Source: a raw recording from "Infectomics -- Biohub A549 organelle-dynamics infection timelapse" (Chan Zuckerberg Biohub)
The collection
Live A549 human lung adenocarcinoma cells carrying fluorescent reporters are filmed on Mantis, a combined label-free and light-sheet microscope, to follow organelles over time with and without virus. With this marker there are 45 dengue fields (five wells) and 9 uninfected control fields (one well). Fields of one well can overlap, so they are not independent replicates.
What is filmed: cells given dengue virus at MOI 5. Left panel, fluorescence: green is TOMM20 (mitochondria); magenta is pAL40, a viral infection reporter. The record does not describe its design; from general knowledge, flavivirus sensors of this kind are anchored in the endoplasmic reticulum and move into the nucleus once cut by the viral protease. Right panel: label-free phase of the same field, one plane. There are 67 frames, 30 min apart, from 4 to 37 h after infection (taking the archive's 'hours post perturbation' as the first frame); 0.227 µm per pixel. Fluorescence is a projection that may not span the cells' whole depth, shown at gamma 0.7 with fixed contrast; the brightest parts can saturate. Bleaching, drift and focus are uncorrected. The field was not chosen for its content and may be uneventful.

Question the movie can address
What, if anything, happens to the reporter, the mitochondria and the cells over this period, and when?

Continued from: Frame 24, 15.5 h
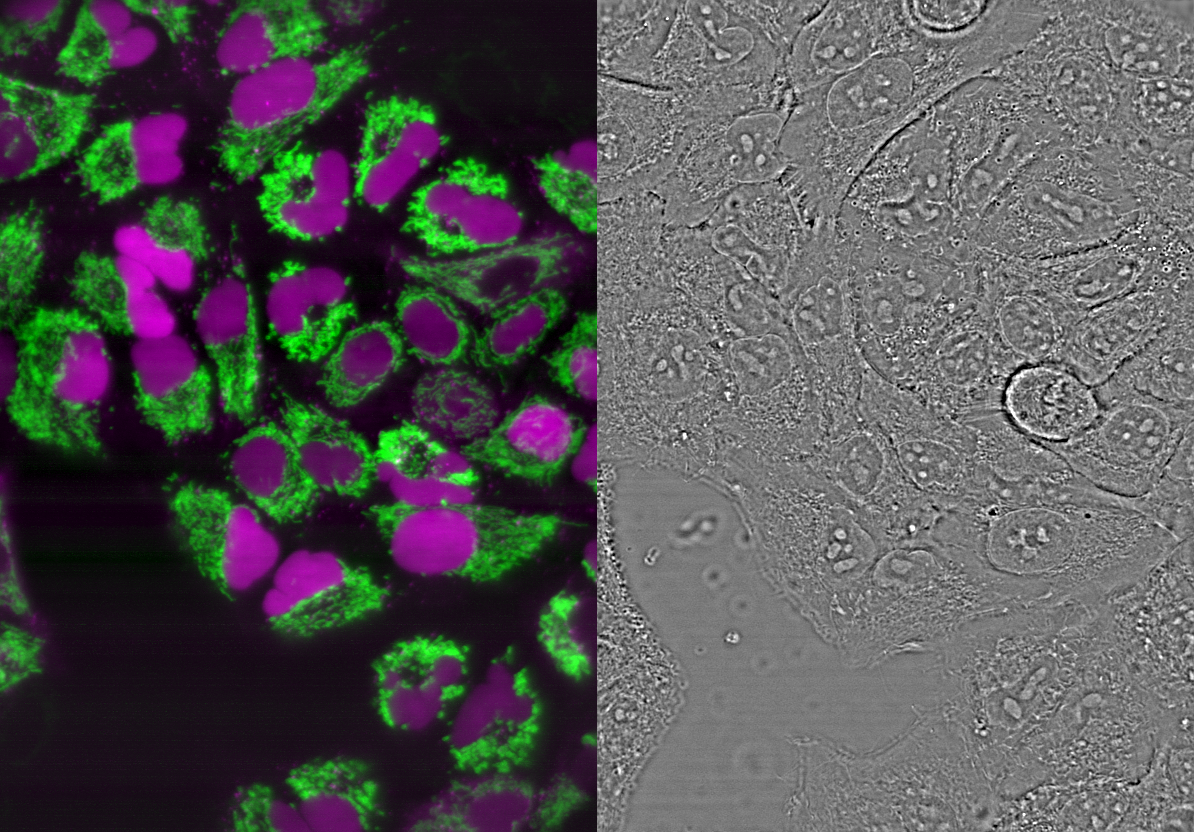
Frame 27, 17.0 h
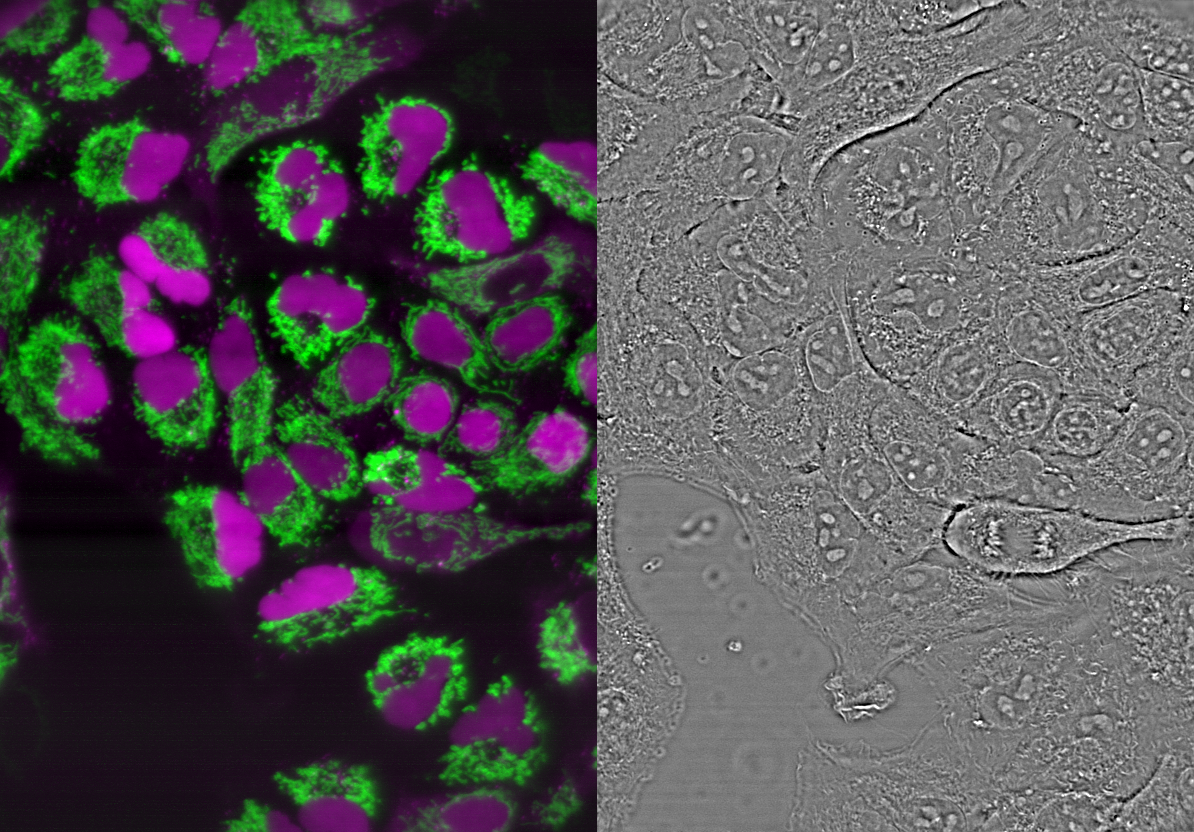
Mitosis again moves pAL40 without destroying it. The central-right cell splits by 16 h into two small daughters with faint central reporter, and by 16.5 h their compact nuclei are brightly filled. They outshine the pair born above them at 13.5 h, whose mother was darker, supporting the idea that daughters inherit a pool of free, importable reporter.

The large bright cell at the island's edge, apparently the undivided partner followed earlier, keeps a full nucleus through 16 h. By 16.5 h its reporter has spread through the cell, as expected after envelope breakdown, and at 17 h phase shows two separating chromosome plates: anaphase. It keeps a long process instead of rounding fully, and its mitochondrial filaments lie mostly around the spindle. An upper cell loses its nuclear pAL40 between 16.5 and 17 h, probably also entering mitosis.

The elongated cell still excludes reporter. So strong nuclear signal at 17 h is compatible with division, and interphase mitochondria show no obvious collapse.

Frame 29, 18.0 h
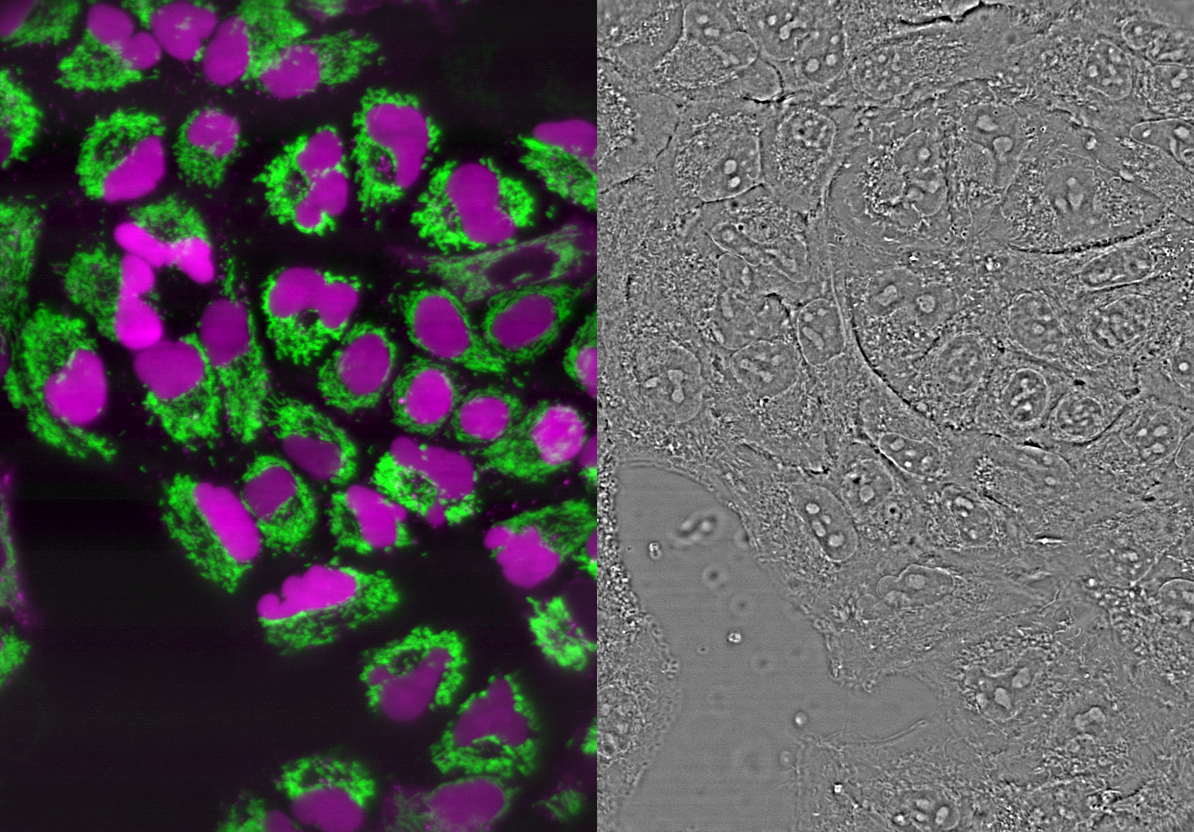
Both mitoses finish cleanly, and their daughters recapture pAL40 within half an hour of anaphase. The bright edge cell caught in anaphase at 17 h has become two well-separated cells by 17.5 h, each with a smooth, bright nucleus. The upper cell that had lost its nuclear signal shows two separating chromosome plates at 17.5 h, confirming mitosis, and by 18 h two daughters hold moderately bright nuclei. The dimmer mother again gives dimmer daughters, which fits inheritance of a free reporter pool.

New nuclei soon change shape. The edge cell's daughters have nearly round nuclei at 17.5 h but bulging, lobed ones by 18 h, and a neighbouring edge nucleus becomes scalloped. Uneven envelope expansion, cytoskeletal pulling or a growing perinuclear compartment could do this; a viral cause is only a guess.

The elongated cell still excludes reporter. Mitochondria are filamentous in some cells and shorter and thicker in several with large lobed nuclei, a difference already present at 17 h, so no new collapse is evident.

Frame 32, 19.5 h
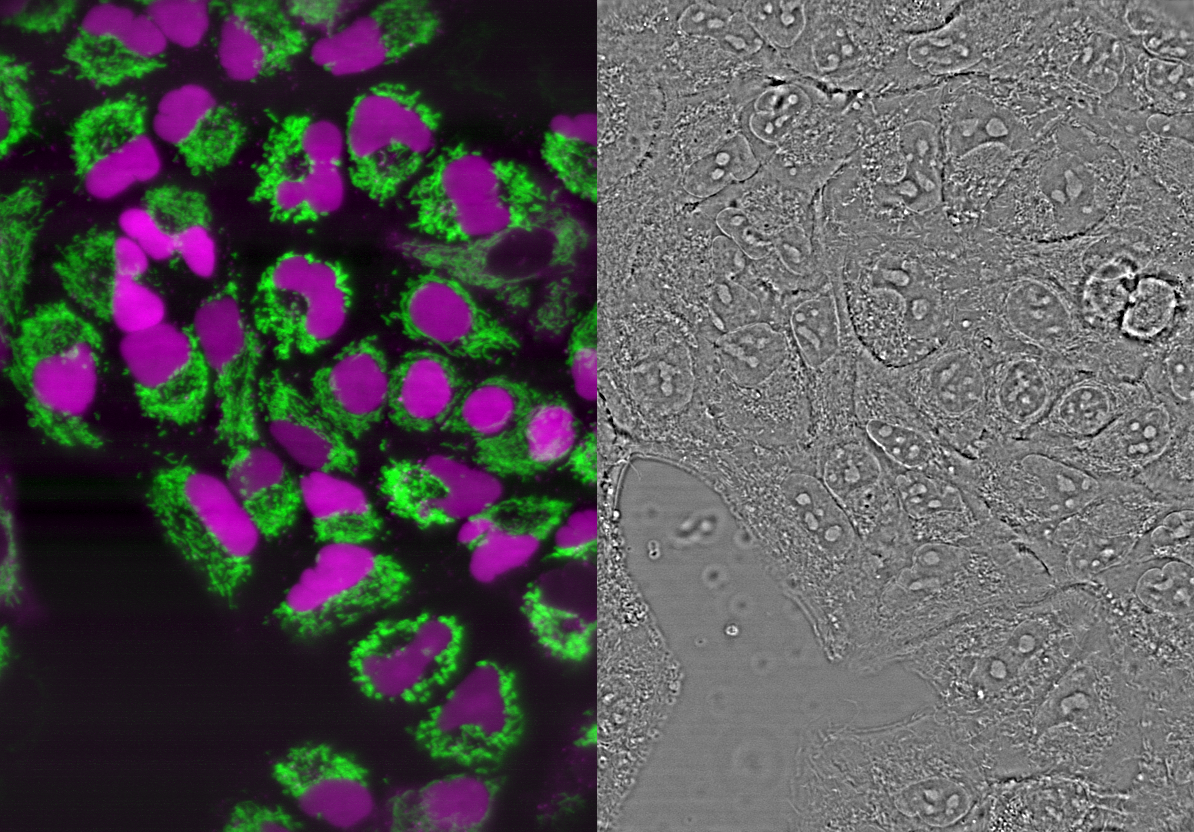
The only clear new division comes from the cell just below the reporter-excluding elongated cell. It keeps a pAL40-filled nucleus through 18.5 h, then loses it by 19 h as it rounds in phase with its mitochondria in a loose ring. By 19.5 h two refractile daughters lie pressed together. They show almost no reporter and little TOMM20, probably because nuclei have barely re-formed and the rounded cells extend beyond the fluorescence projection.

Elsewhere pAL40 has reached a plateau, with unequal brightness persisting between nuclei, and the elongated cell still excludes it.

Interphase organelles are polarising. In several small cells, the nucleus moves to one side while mitochondria gather into a cap on the other. A large central nucleus curls further around a mitochondria-poor pocket. In other cells, flavivirus replication membranes bend nuclei into kidney shapes, so infection could contribute, but centrosome and Golgi repositioning could also do this. TOMM20 shows no general mitochondrial collapse.

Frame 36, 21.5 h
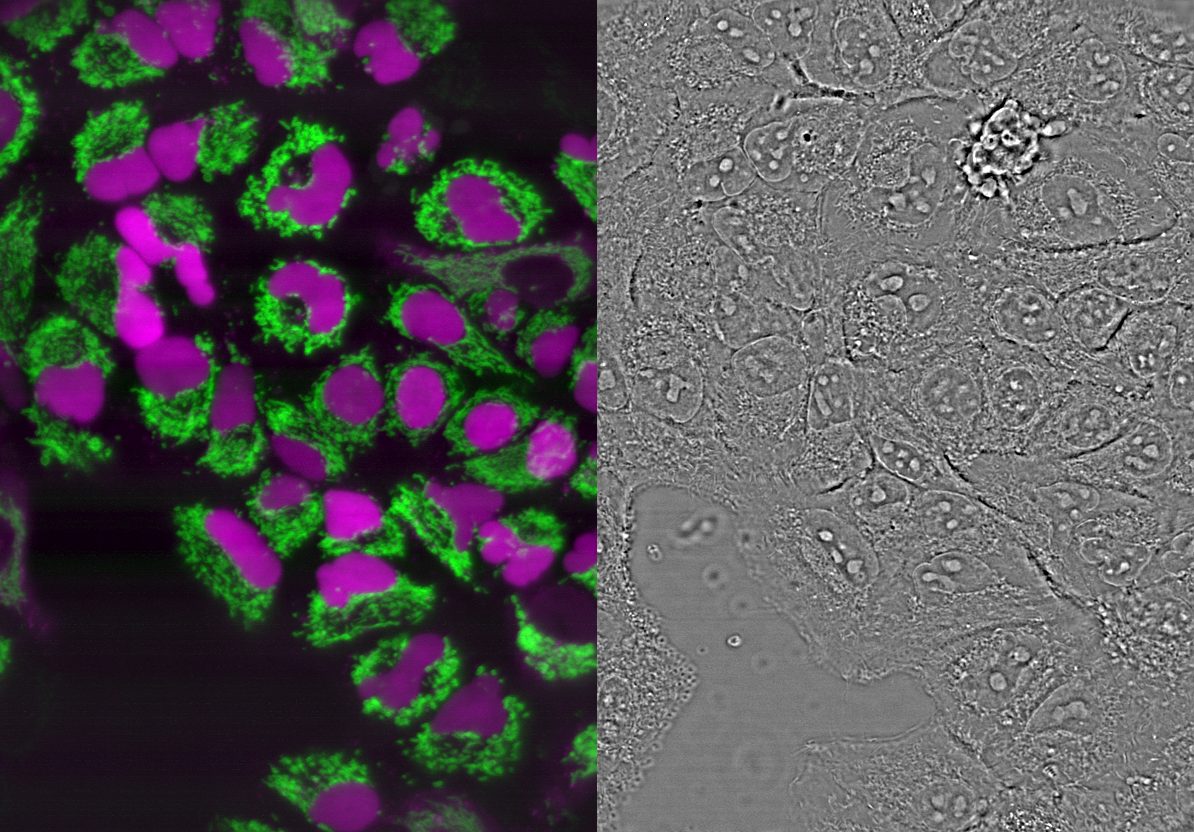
The island now loses its first clear cell, probably to apoptosis. An upper cell with a reporter-filled, notched nucleus is still spread at 21 h. By 21.5 h it has collapsed into a cluster of refractile blebs, its pAL40 packed into small lumps and its mitochondrial network largely gone from view. Mitosis here gave smooth rounding and cell-wide reporter haze, so this looks more like caspase-driven contraction and nuclear breakup, although no caspase or DNA marker confirms it. Dengue may have triggered it, but its neighbours have equal or stronger nuclear pAL40 and survive, so reporter entry alone does not predict death. No mitochondrial collapse is visible half an hour beforehand.

The 19.5 h daughters flatten by 20 h and regain nuclear pAL40 unequally: one nucleus expands and brightens, while its sister's stays small and dim. The elongated cell above them still excludes reporter. Several interphase nuclei remain horseshoe-shaped around a perinuclear compartment, with surviving mitochondria still tubular.

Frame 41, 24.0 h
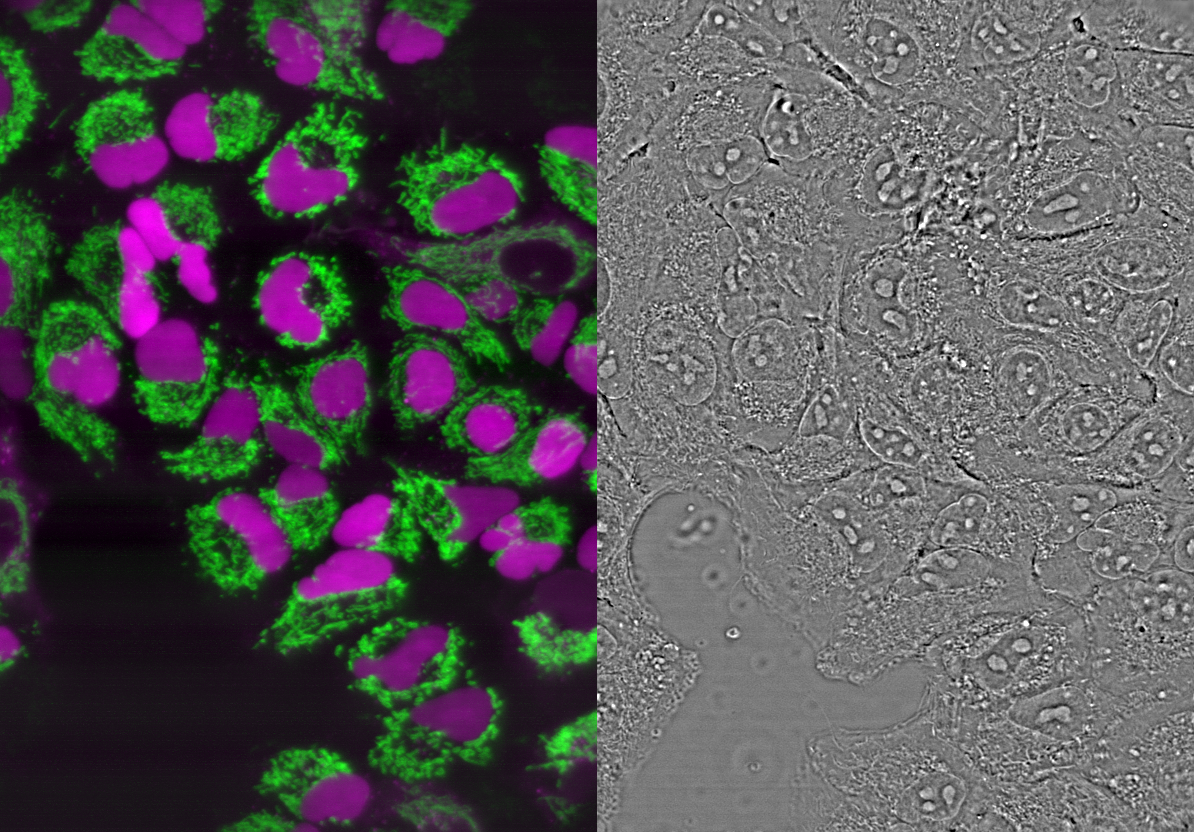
The dying cell has disintegrated without visibly harming its neighbours. Its pAL40 lumps almost vanish between 21.5 and 22 h, probably because its membrane became permeable and soluble reporter leaked out, though fragments may also have left the projection. Its refractile blebs then loosen into granular debris by 24 h. Surrounding cells keep full nuclei and tubular TOMM20 networks, so death has not spread.

The two horseshoe nuclei are turning while keeping their pockets. The central one swings its opening roughly half a turn by 24 h, and the one above turns less, the opposite way. In other cells, dynein pulling along microtubules rotates nuclei, and the pocket may house the centrosome, Golgi or remodelled ER.

No cell rounds up for mitosis here, unlike the frequent divisions earlier. Most cells may simply have divided recently; crowding or viral arrest is possible but untested. Nuclear pAL40 stays at its unequal plateau, and the elongated cell still excludes it, so no new conversion is evident.

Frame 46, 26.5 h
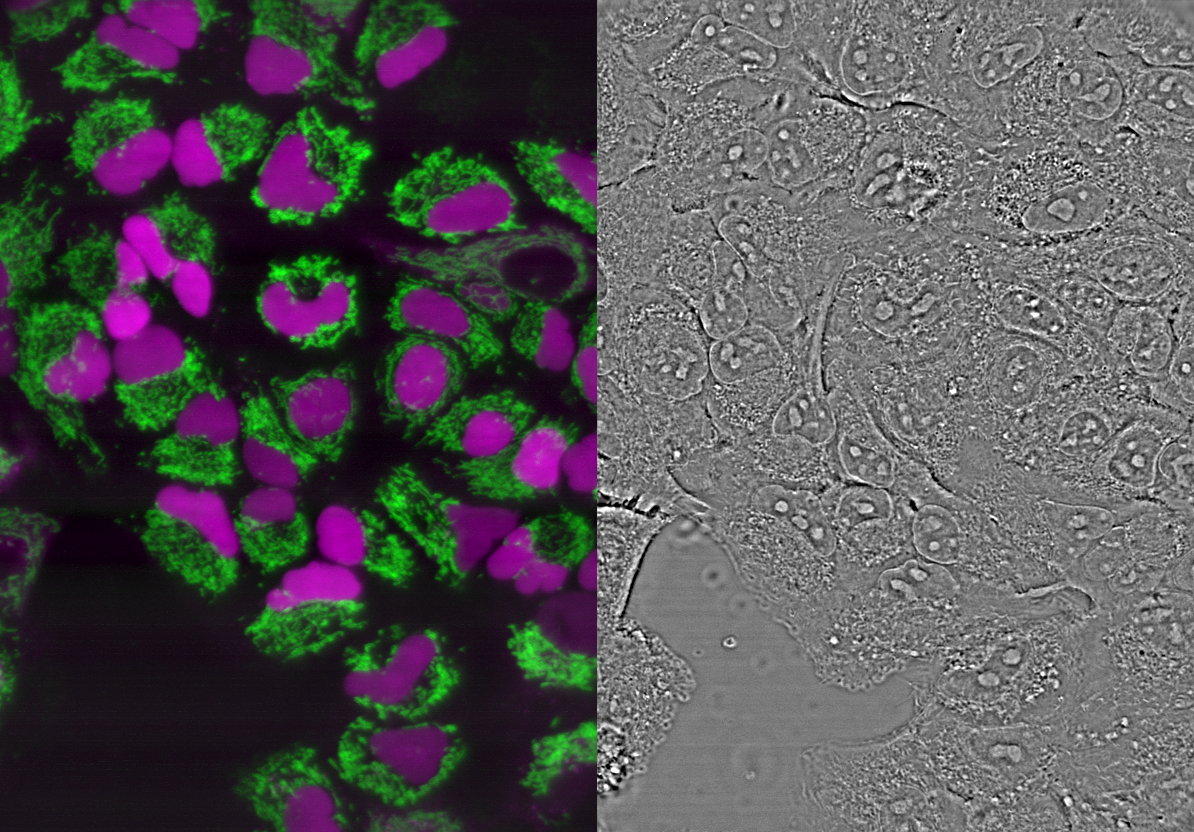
The brightest reporter-positive cells at the side of the island are now deforming their nuclei strongly without dividing. By 26.5 h one long nucleus is pinched into two rounded, pAL40-filled lobes, although phase still shows one continuous outline around them, and its neighbour has two large lobes joined by little visible bridge. Neither cell rounded or released its reporter, so this is interphase remodelling, perhaps by cytoskeletal squeezing or virus-expanded ER.

The central horseshoe nucleus turns further by 25 h, then holds with mitochondria ringing its pocket, as if its rotation had settled.

The dead cell's debris gathers into a smaller clump over the pocket of the horseshoe-nucleus cell beside it, which may be engulfing it, although debris lying on top would look similar. An upper-right cell develops conspicuous cytoplasmic granules at 26.5 h, possibly vacuoles or early stress, yet keeps its nuclear pAL40 and TOMM20 network.

There is still no cell division. The elongated cell still excludes reporter, and it is not alone: a spread cell across the gap also has a dark nucleus ringed by long mitochondrial filaments from about 24.5 h, when it comes fully into view. It pulls back its free edge at 26.5 h, as if preparing to round up.

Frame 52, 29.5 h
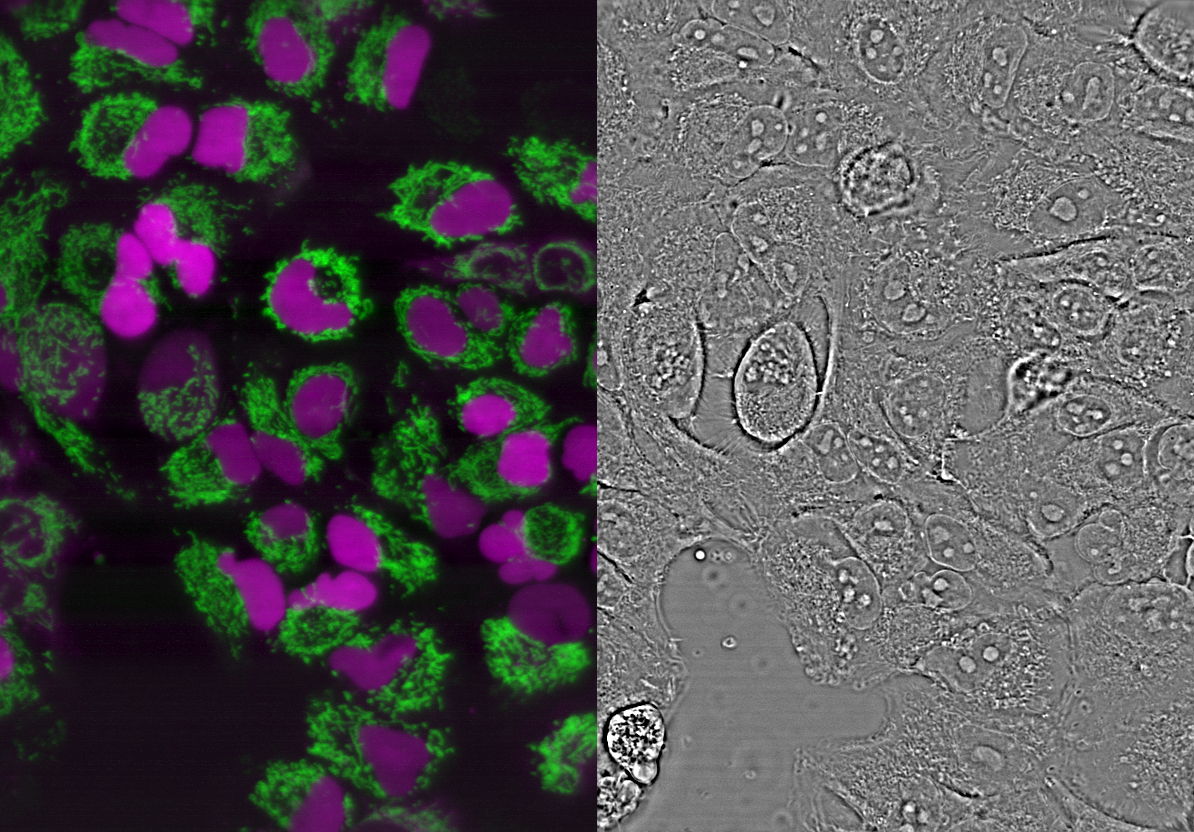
Cell loss now accelerates, while division resumes first in cells that exclude the reporter. A central-right reporter-positive cell with an intact nucleus and TOMM20 network at 27 h is a bleb cluster by 27.5 h; its pAL40 falls into faint lumps and its remains shrivel, resembling the earlier apoptosis. The upper horseshoe-nucleus cell, beside the old debris, abruptly loses most reporter and TOMM20 at 29 h and becomes rough and rounded, probably dying. Across the gap a cell blebs at 27 h and stays as a round, refractile body, probably another death.

The reporter-excluding cell across the gap rounds up at 27 h and by 28 h is two spread daughters, their nuclei still dark and ringed by filaments. The elongated reporter-excluding cell contracts at 28 h and by 29 h has also divided into two cells with dark nuclei. Mitosis alone therefore does not load nuclei; free reporter has to be present first, and these two lineages may be uninfected, resistant or low in reporter.

The granular upper-right cell's vacuoles swell, spreading its mitochondria into strands, then look smaller by 29.5 h with the nucleus still full; recovery and failure cannot yet be told apart. Two neighbouring reporter-positive cells suddenly retract and dim at 29.5 h; mitosis or early death remains unresolved.

